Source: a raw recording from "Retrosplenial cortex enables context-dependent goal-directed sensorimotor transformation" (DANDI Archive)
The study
Thirsty head-fixed mice learn to lick for water within 1 s of a 3 ms single-whisker deflection, but only while one of two background noises plays (alternating every 20 trials). Licking after a 10 ms tone is always rewarded. The study asks how context changes the flow of cortical activity from sensation to movement.

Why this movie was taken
It is one of many sessions, which include calcium-insensitive controls and, in some, laser spots on cortex; this excerpt was not chosen for its content. Awake mouse PB177, left dorsal cortex, widefield through the cleared skull; jRGECO1a (line inferred), brighter means more population calcium. One panel, dF/F minus each pixel's 25th percentile, -1.9% (black) to +7.9% (white). Anterior right, lateral up, midline along the bottom; the top right corner is outside the brain. 200 frames, 0-29.85 s, 0.15 s each (15 raw frames averaged); 27.8 µm pixels. Events: 2.9 s whisker, brown noise (rewarded), first lick ~3.3 s, water; 13.5 s tone, first lick ~13.8 s, water; 24.1 s whisker, pink noise (not rewarded), no lick response. Other movements are unlisted. Single cells are not resolved; blood volume also alters brightness; no haemodynamic, motion or bleaching correction was applied here.

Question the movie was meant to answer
Does cortical signal change around each stimulus and lick, where and when, and does it differ between the trials?

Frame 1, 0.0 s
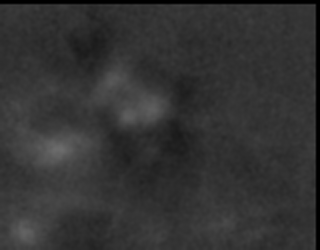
The dorsal cortex of this awake mouse links touch to action. A whisker deflection normally drives trigeminal brainstem and then thalamus, which excites the contralateral barrel cortex. From there, activity reaches secondary somatosensory and whisker motor cortex within tens of milliseconds, and in trained mice it can recruit frontal tongue-jaw areas that help drive licking. Spiking and depolarisation let calcium into neurons, where jRGECO1a binds it and brightens, so each pixel pools many cell bodies and much neuropil. The experiment probes whether background noise, which sets the whisker's meaning, changes this flow; the always-rewarded tone gives a lick started by sound.

About 2.9 s before the first whisker stimulus, the cortex is not silent but shows weak, patchy activity. Modest signal occupies a lobed mid-lateral region, probably somatosensory cortex, and a more posterior and medial area, possibly visual or parietal. A small posterior spot at the midline could be retrosplenial cortex, but blood in a large vein or brain motion is at least as likely, because the posterior midline also brightens in a calcium-insensitive control mouse. Frontal cortex is comparatively even and dim, with no sign of a strong, widespread movement-related response. Such patches fit the spontaneous or small-movement activity known in awake mice, though blood volume may shape the darker areas between them. A single frame cannot show whether they are rising or fading.

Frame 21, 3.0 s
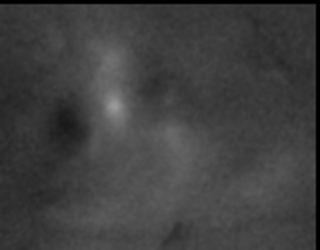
Touch reaches the cortex. In the first frame after the deflection and before the first lick, a compact focus lights up where the whisker's barrel column should lie, rising about 4%. A weaker rise of about 2.4% appears lateral to it, where secondary whisker cortex should be. In other work a single-whisker deflection evokes just such a pair of foci (PMC8285666); a 0.15 s frame blurs their order. The focus was absent one frame earlier, is small and is the brightest signal so far, which favours a sensory response over a chance patch, though one trial cannot prove it.

Before this, the cortex rose broadly but briefly at 1.2 s and again at 2.4 s, with deep local dips in posterior cortex between them, as spontaneous activity or small movements might produce. The second rise had gone by 2.85 s, so the gain of about 1–2.5% that now spreads through limb and frontal cortex is new. Early spread of the touch signal and the start of movement could both contribute: in a related task the whiskers began to move about 30 ms after the deflection (PMC13346651). The dark area posterior to the focus resembles the earlier dips. Tongue-jaw cortex shows no distinct focus yet.

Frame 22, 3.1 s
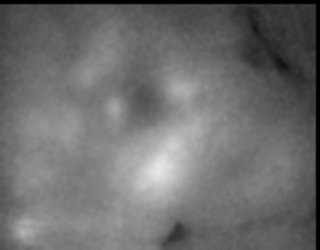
Within one frame, activity spreads from a local touch response to much of the dorsal cortex. The barrel focus persists but barely brightens while its surroundings rise, so its local contrast falls by about a third, as expected if the sensory response is levelling off. The strongest rise (about 6.6%) is now anteromedial to it, in an elongated band probably spanning hindlimb and forelimb somatosensory cortex and perhaps adjoining motor cortex. A separate anterolateral patch lies close to tongue-jaw somatosensory cortex, and tongue-jaw motor cortex rises too, though diffusely.

The frame covers about 0.25–0.4 s after the deflection and ends around the first recorded lick. In a closely related task the jaw opened about 0.1 s and the tongue protruded about 0.2 s after the deflection (PMC13346651). The mouse is therefore probably already moving its mouth and perhaps its body, so motor commands and sensory feedback are mixed. Whisker-evoked spread or arousal could also contribute. Posterior cortex brightens as well, including the formerly dark area. The rise is too fast to be mainly slow blood-volume change. Brain motion or blood may sharpen the dark anterolateral edge and the bright posterior midline spot, since a calcium-insensitive control mouse darkens and brightens in those regions around licking.

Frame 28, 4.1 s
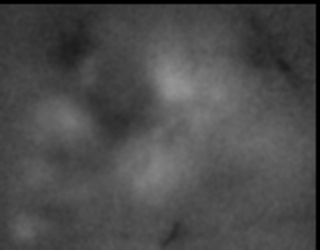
The cortex moves from touch to lick-related activity, then quiets. The barrel focus has nearly lost its contrast by 3.3 s, as expected of a brief sensory response. Around the first lick (~3.3 s), the medial, probably hindlimb-trunk, band and the anterolateral patch beside tongue-jaw somatosensory cortex both peak. By 3.5 s an arc spans from that patch into frontal cortex, where tongue-jaw motor cortex peaks at about 4.2%. About two thirds of that level was already present in the previous note's frame, so recruitment begins around or just before the first spout contact. The arc probably mixes motor command, tongue and jaw feedback and reward; this trial does not show it driving the first lick.

From 3.6 s most areas fade. The medial band halves in about 0.45 s, close to jRGECO1a's own half-decay of about 0.4 s in mouse visual cortex (PMC4846379), so its drive may have stopped abruptly. It falls furthest, leaving the tongue-jaw patch brightest at 4.1 s, consistent with continued licking. The barrel column returns to about its pre-stimulus level, so its darkness beside bright neighbours needs neither inhibition nor blood to explain it. Only a posterolateral area near auditory cortex dips slightly below baseline, where blood or motion could contribute.

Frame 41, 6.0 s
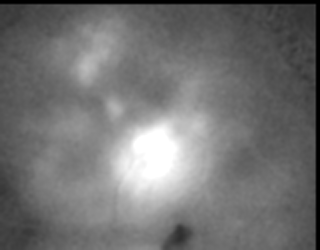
Lick-related activity gives way to a much larger, probably body-movement response with no listed stimulus. The tongue-jaw patch fades until it is barely distinct at 5.1 s, consistent with licking slowing or ending, although later licks are not listed. The medial hindlimb-trunk region is already rising by then. It flares by 5.4 s, partly subsides at 5.6–5.7 s and exceeds the display range over a larger area at 6.0 s.

Two surges suggest repeated pushing or postural adjustment, mixing motor drive with feedback from limbs and trunk. Whisker cortex joins in. A compact spot grows at the same place as the earlier touch focus, and at 6.0 s it is at least as bright (about 4.5%) as it was just after the deflection. Secondary whisker cortex and a posterolateral band between it and auditory cortex brighten in step. The mouse is therefore probably whisking or touching something with its whiskers, although nothing here films them. Such fast reversals favour calcium over slow blood-volume change. The brief posteromedial darkening at 5.7 s lies near the midline and could be motion or blood.

This unprompted activity exceeds the first whisker response, so similar movements could obscure comparisons between trials.

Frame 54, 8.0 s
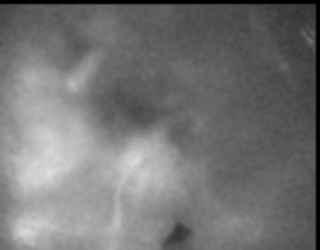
The cortex's probable movement response continues with a further surge, then subsides in the limb areas as activity emerges in posterior, probably visual, cortex. The medial hindlimb-trunk region dips to about 6.4% at 6.8 s, then exceeds the display range again at 7.1–7.2 s over as large an area as before. At 7.2 s the whole field reaches its highest average so far and frontal cortex rises briefly to about 3–4%, so a third bout of movement or arousal is likely. Limb activity then falls to about 5% by 7.5 s and holds there. An adjoining anterolateral lobe, in probable forelimb cortex, peaked earlier, at about 6.2 s, as if limbs were engaged in sequence.

The posterior response starts as a faint patch by 6.8 s, rises sharply with the surge, dips at 7.5 s and spreads medially by 8.0 s. No listed stimulus explains it; arousal or visual input from self-motion might.

The whisker column stays bright through the surge and drops to about 1.5% by 8.0 s, still above baseline, so falling neuronal activity explains it without a need for blood. The posterolateral band stays in one place between secondary whisker and auditory cortex, now sharp-edged. The posterior midline flips between dark and bright with a vessel-like line, suggesting motion or blood, which may also inflate the medial frontal rise.

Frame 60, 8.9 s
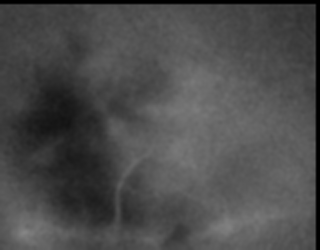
The cortex leaves its post-movement state in two rapid steps, with no listed stimulus. The medial hindlimb-trunk region holds its signal until 8.2 s, then drops sharply by 8.4 s, as if a last effort had ended. The probable visual area fades more gradually, shrinking to a small focus by 8.7 s as if fewer neurons remained active.

Between 8.7 and 8.9 s a broad posterior territory, including that area, abruptly loses about 4% and falls below baseline. jRGECO1a's half-decay of about 0.4 s in mouse cortex (PMC4846379) would allow only about a quarter of a calcium signal to fade in that time, so a stop in firing alone does not easily account for the speed. Blood volume usually changes over a second or so, and the vessel-like line stays in place, arguing against a large sideways shift. A calcium-insensitive control mouse shows no local posterior loss of this size, which keeps a synchronous loss of neuronal activity in play, although one control cannot exclude an optical contribution. A faint streak survives where the focus was. Central and anterior cortex brighten only slightly and diffusely, without a distinct lick-like pattern.

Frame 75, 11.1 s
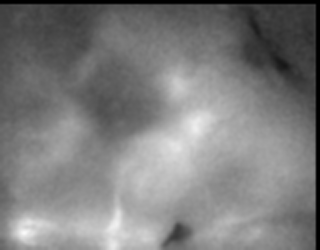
The cortex first passes through local posterior losses and spontaneous-looking activity, then enters another broad, probably movement-related response about 2.4 s before the tone. The posterior loss partly lifts, returns, and at 9.6 s becomes a smooth oval below the display range that lasts a single frame. That reversal is too fast for ordinary blood-volume change, and its sharp outline is hard to match to cortical areas. A calcium-insensitive control mouse shows no such oval, so a brief, shared drop in neuronal activity remains as plausible as an optical disturbance.

By 10.2 s a modest patch lights up in probable visual cortex, and by 10.4 s another near tongue-jaw somatosensory cortex. Frontal cortex and the midline rise slightly from 10.5 s. By 11.1 s the medial hindlimb-trunk area, a forelimb focus and the same tongue-jaw patch that lit up during licking are strong, and tongue-jaw motor cortex is as bright as after the first lick (about 4.4%). The whisker column lags. This suggests limb and trunk movement with arousal and mouth movement; unlisted licks cannot be excluded. The dark anterolateral edge returns, consistent with brain motion, which may also exaggerate the bright midline and medial vessel segment.

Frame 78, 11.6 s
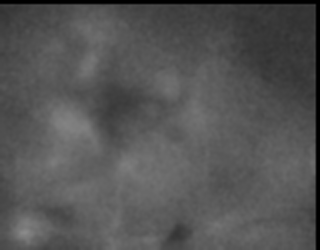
The cortex's movement-related response proves brief, handing over from one region to another and then collapsing within about half a second. By 11.3 s the strongest limb activity has moved posteromedially, from probable forelimb toward hindlimb-trunk cortex, while the forelimb focus weakens and the tongue-jaw patch begins to. The limbs, trunk and mouth may be engaged in turn. A posterolateral cluster lights up at the same time, spanning probable auditory cortex and the border with secondary whisker cortex, perhaps responding to self-made sound or touch. It includes the earlier rod-like band, so that band is probably at least partly cortical.

By 11.6 s nearly all of these areas have dimmed, frontal cortex with them, leaving a modest patch posterior to the barrel region, perhaps visual or parietal, which mainly outlasts its surroundings rather than flares. Ending the drive would let jRGECO1a release calcium, but so fast and widespread a fall may include motion: the medial vessel segment, the posterior midline spot and the dark anterolateral edge fade too. The whisker column stays near or below the field's average throughout, so its neurons show no clear recruitment. The tone is still almost 2 s away.

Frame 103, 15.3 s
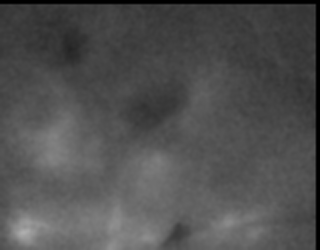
The tone first engages auditory cortex and then a network much like that of the rewarded whisker trial, without a barrel focus. Posterior cortex is still shifting beforehand: a patch posterior to the barrel region turned deeply dark at 12.2 s and recovered by 12.8 s, and probable visual cortex glowed at 13.2–13.4 s. In the frame starting at 13.65 s, just before the first recorded lick (~13.8 s), a compact focus of about 5% lights up where auditory cortex should lie. It reaches about 6% by 13.8–13.95 s, the strongest activity at that site so far and well above its level during whisker-triggered licking, so sound rather than movement probably drives most of it.

Forelimb, tongue-jaw and frontal cortex already rise in that first frame, so sound and the start of movement are not separable there. The later order is clearer. The auditory focus is falling by 14.1 s, the hindlimb-trunk focus peaks at 13.95 s, and the tongue-jaw patch peaks last, at 14.1 s. The arc into frontal cortex probably mixes lick command, tongue-jaw feedback, body movement and reward. Barrel cortex stays comparatively dim. By 14.7 s most activity has collapsed, with the tongue-jaw patch lingering, consistent with continued licking; by 15.3 s modest visual and medial signals remain.

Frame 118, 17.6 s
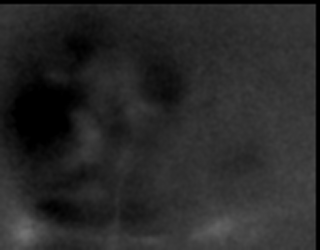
With no listed stimulus, the cortex shows one brief broad rise, then posterior and central-lateral cortex activate together and fall deeply quiet. By 16.1 s the lick-related signals have largely faded. At 16.2 s the medial limb region, whisker column and medial frontal cortex rise together for about 0.3 s, with a darker anterolateral edge, so a small movement or arousal is likely. A probable visual patch strengthens at 16.5 s, and by 16.8 s it forms a broad territory beside a second one that covers the anterior part of the barrel region, up to tongue-jaw somatosensory cortex; the whisker column itself barely changes. Frontal cortex stays even and the limb areas do not flare, so this looks more like spontaneous sensory activity than licking or vigorous movement.

Both territories fade by 17.1 s, while a modest medial hindlimb-trunk patch peaks at 17.3 s. By 17.4 s the cortex dims overall, and by 17.6 s the probable visual area lies below the display range with a second dip near tongue-jaw cortex. These dips partly overlap the areas just active, which fits local neuronal silence after shared excitation; up and down states do alternate in cortical neurons of quietly awake mice (PMC5444901). Blood volume may deepen the loss, but is unlikely to explain its speed alone.

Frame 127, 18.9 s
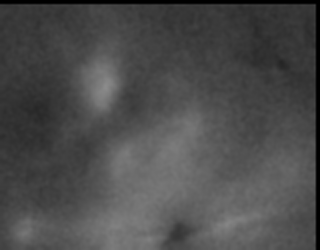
The posterior half of the cortex drops into a brief, shared silence, then recovers and gives way to a broad, active state with no listed stimulus. At 17.7 s the separate dips have merged into one territory below the display range, covering visual, auditory and whisker cortex and reaching the limb region. Frontal cortex loses only about 1%, so this is not a uniform change in light. The loss is deepest for a single frame and mostly lifts by 17.9 s, last in lateral cortex. Two small foci appear at 18.3 s, one just lateral to the whisker column, and the probable visual area dips again at 18.5 s. Repeated silence and return resembles the slow synchronised fluctuations of quiet wakefulness, though the depth and speed of the 17.7 s loss still leave room for an optical or blood contribution.

From 18.6 s the pattern changes. By 18.9 s a patch between primary and secondary whisker cortex reaches about 3%, and the medial limb-trunk region rises broadly, extending faintly into frontal cortex. Whisking, arousal or early movement probably drives this; no deflection was delivered. The dark anterolateral streak returns, hinting at brain motion. No distinct licking arc forms.

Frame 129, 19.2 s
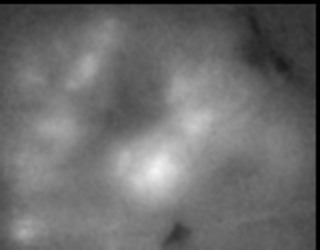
The cortex's early arousal or movement state becomes a full, probably body-movement response, still with no listed stimulus. By 19.1 s the medial hindlimb-trunk region and an adjoining probable forelimb focus light up as one elongated band. By 19.2 s the strongest activity lies posteromedially within that region, while the forelimb focus holds. The same order appeared at 11.1–11.3 s, which suggests a recurring movement such as a push or postural shift, with motor drive and limb feedback mixed.

The tongue-jaw site and tongue-jaw motor cortex also rise, to about 4.3 and 3.5%, close to their levels in the tone trial. Mouth movement or an unlisted lick is therefore possible, although the arc is less distinct. The patch between primary and secondary whisker cortex gives way to the posterolateral rod-like band, and the whisker column itself fades, so any whisker activity precedes the main movement. The band may be auditory or secondary somatosensory cortex sensing self-made sound or touch. Probable visual cortex brightens too, as expected of arousal.

The rise is too fast to be mainly blood volume. The sharper dark anterolateral edge suggests brain motion accompanies it, but the ordered regional shift favours calcium.

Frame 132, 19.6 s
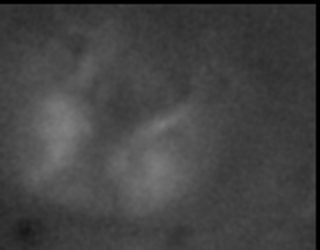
The cortex ends its probable movement response within about 0.4 s, leaving the probable visual cortex as its most active area. Frontal and tongue-jaw signals fall first. At 19.4 s the hindlimb-trunk region is still strong and extends posteromedially, while the posterolateral cluster broadens and peaks, as a late sensory response to self-made sound or touch might. Both then fade together by 19.6 s.

The visual patch barely brightens but widens and holds much of its signal, so it mainly outlasts its neighbours. Posterior activity also followed the limb responses at 6.9–8.0 s and 11.6 s, suggesting a recurring sequence, perhaps from arousal or self-motion. The posterior midline spot turns dark, more in the manner of blood or motion than of retrosplenial neurons.

Hindlimb-trunk activity halves in roughly 0.4 s, about the half-decay of jRGECO1a in mouse cortex (PMC4846379), so an abrupt end to its drive is enough to explain it. Tongue-jaw and frontal signals fall faster than that, and reduced brain motion may contribute, since the dark anterolateral edge fades too. The thin streak between barrel and limb cortex, sharper than most cortical activity, may be a vessel.

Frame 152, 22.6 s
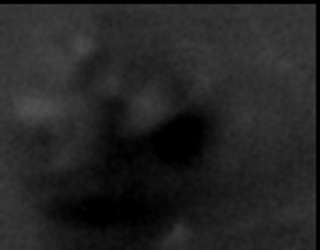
The cortex settles from its movement response into patchy activity broken by local silences, with no listed stimulus. A far posterolateral patch, perhaps auditory or lateral visual cortex, joins the shrinking visual focus at 20.1 s. The visual area then turns dark at 20.6 s, briefly lifts, darkens again at 20.9–21.0 s with a bright rim, and lights up by 21.3 s. At 22.2–22.5 s activity favours a patch in the anterior part of the barrel region and a smaller one near tongue-jaw cortex. The column of the stimulated whisker stays near baseline, so this need not be whisking; spontaneous drive would do.

By 22.6 s a compact oval in probable limb cortex and a broad posteromedial territory fall to the bottom of the range, while the anterior barrel patch fades and frontal cortex stays fairly even. Such alternation fits the local synchronised states of quiet wakefulness, now reaching limb cortex. Blood may deepen the loss, but seems too slow to explain it alone. The oval's sharp lateral edge follows the earlier vessel-like streak, so an optical contribution remains possible. The next whisker stimulus, 1.5 s away, may meet an uneven baseline.

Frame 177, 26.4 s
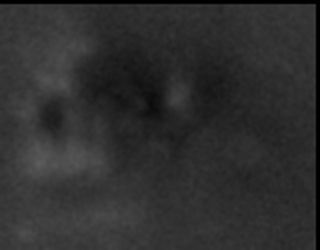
On the unrewarded trial the whisker still excites barrel cortex, but no lick-like response follows. By 23.3 s the limb and posteromedial silences had largely lifted, but the limb dip returned by 23.9 s, so the input at 24.1 s met an uneven baseline. In the next frame, at 24.15 s, a small focus appears at the same place as on the rewarded trial, with a faint rise in secondary whisker cortex. It gains about 1.6%, against about 4% before, and keeps its contrast for 0.6 s. At 24.3 s the formerly dark limb region rises to about 2% and medial frontal cortex by about 1%; a small movement, arousal, spread from the whisker response or rebound could explain this. The limb signal lasts until 24.6 s. The tongue-jaw patch and frontal arc are missing, as expected without licking. The weaker focus might reflect context, but baseline and trial-to-trial variation are equally possible.

Quiet-state alternation then continues. Probable visual cortex lights up at 25.0–25.2 s while limb cortex darkens. At 25.5 s most of posterior cortex falls below the display range for one frame. A smaller dark oval with a bright rim follows at 25.8 s, and visual cortex rebounds strongly at 26.0–26.1 s. By 26.4 s the barrel region dims around a small anterior focus. Local silence and rebound fit, with blood possibly contributing.

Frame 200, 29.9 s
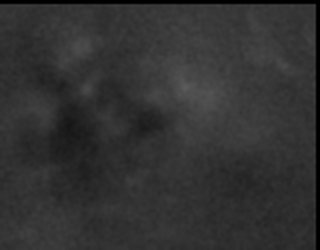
The cortex ends the recording in quiet-state alternation, with no listed stimulus. Barrel and visual cortex brighten together at 26.6–26.7 s and fade by 27.0 s. At 27.5 s the whisker column lights up on its own to about 2%, brighter than after the unrewarded deflection, with foci in probable visual and then medial hindlimb-trunk cortex. Without a frontal arc or broad limb flare, spontaneous drive, whisking or a small movement fits better than licking. It also warns that a focus at this site is not proof of touch.

By 28.2 s a round territory in posterior cortex falls below the display range with a bright medial rim, while a patch in the anterior barrel region glows, and it mostly recovers by 28.7 s. The same site darkened at 25.8 and 26.4 s. A silence-prone local network is possible, as is a local vascular or optical cause. By 29.9 s posterior cortex is dim and the tongue-jaw somatosensory site rises faintly.

Among the three stimulus trials only the two with licks recruited the tongue-jaw and frontal arc, but similar activity also rose without a listed event at 11.1 and 19.2 s. Single trials on this shifting background cannot isolate context.

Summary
Dorsal cortex links touch and sound to movement, and jRGECO1a reports pooled neuronal calcium. After the first whisker deflection, a compact focus lit up in barrel cortex with a weaker one in secondary whisker cortex (3.0 s). One frame later (3.1 s), around the time the jaw and tongue would start to move, activity had spread to limb and tongue-jaw cortex. A frontal arc was clear by 3.5 s, mixing lick command, tongue-jaw feedback and reward. The tone lit an auditory focus (from 13.65 s), followed by a similar arc (14.1 s). On the unrewarded trial a weaker focus appeared at the same barrel site (24.15 s), then a modest medial limb rise (24.3–24.6 s), but no tongue-jaw or frontal arc.

Between trials, probable body movements drove some of the largest responses, at 5.3–7.2, 11.1–11.3 and 19.1–19.4 s. They centred on hindlimb-trunk cortex, with visual or parietal activity outlasting or following them. Tongue-jaw and frontal areas also rose strongly at 11.1 and 19.2 s, and whisker cortex at 6.0 s. In calmer periods, patches alternated with local dips, notably at 9.6, 17.7, 22.6, 25.5 and 28.2 s. By 29.9 s the cortex was dim and patchy.

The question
The movie answers partly. Signal changes around all three stimuli. Both whisker trials show a focus at the same barrel site in the first frame after the deflection, about 4% on the rewarded trial and 1.6% on the unrewarded one. The tone trial shows an auditory focus (about 5–6%) and no barrel focus. Both lick trials then recruit limb, tongue-jaw and frontal cortex around lick onset; the unrewarded trial does not. At 0.15 s per frame, sound, touch and the start of movement overlap, so the order from sensation to motor command is not resolved. Context, licking, reward and prior state differ together, and there is one trial of each type. Unprompted responses (6.0, 11.1, 19.2 s) match or exceed the evoked ones, and the whisker column also lit up without a stimulus (27.5 s). The movie therefore suggests that touch reaches barrel cortex in both contexts, but cannot show that context weakens it or blocks the flow of activity.

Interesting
1. Limb activity shifts posteromedially, from forelimb toward hindlimb-trunk cortex, at 11.1–11.3 and 19.1–19.2 s, and also during the tone lick (13.65–13.95 s). Posterior activity outlasts it by 11.6, 14.4 and 19.6 s. A stereotyped push may accompany both licking and unprompted movement, followed by arousal or visual self-motion signals. Confidence is moderate for the sequence and low for the cause. Limb and pupil video, repeated in darkness, could test it.

2. The whisker column behaves differently between movements. At 6.0 s it is as bright as after touch, but at 11.1 and 19.2 s it stays at or below the field's average while limb and tongue-jaw cortex are active. The mouse may whisk in only some movements, or touch input may be suppressed in others. The pattern is clear; its cause is uncertain. Whisker video and recordings of inhibitory and excitatory barrel-cortex cells would separate these.

3. Posterior cortex repeatedly falls dark and returns, often within one or two frames (9.6, 17.7, 25.5 s) and sometimes with sharp edges. A calcium-insensitive control mouse shows no such local dips, and another session of this mouse does show posterior losses, so a local neuronal off-state is plausible. The losses can look faster than jRGECO1a's half-decay of about 0.4 s (PMC4846379), and blood and brain motion were not corrected, so confidence is low to moderate. Simultaneous electrophysiology and reflectance imaging would show whether firing stops.

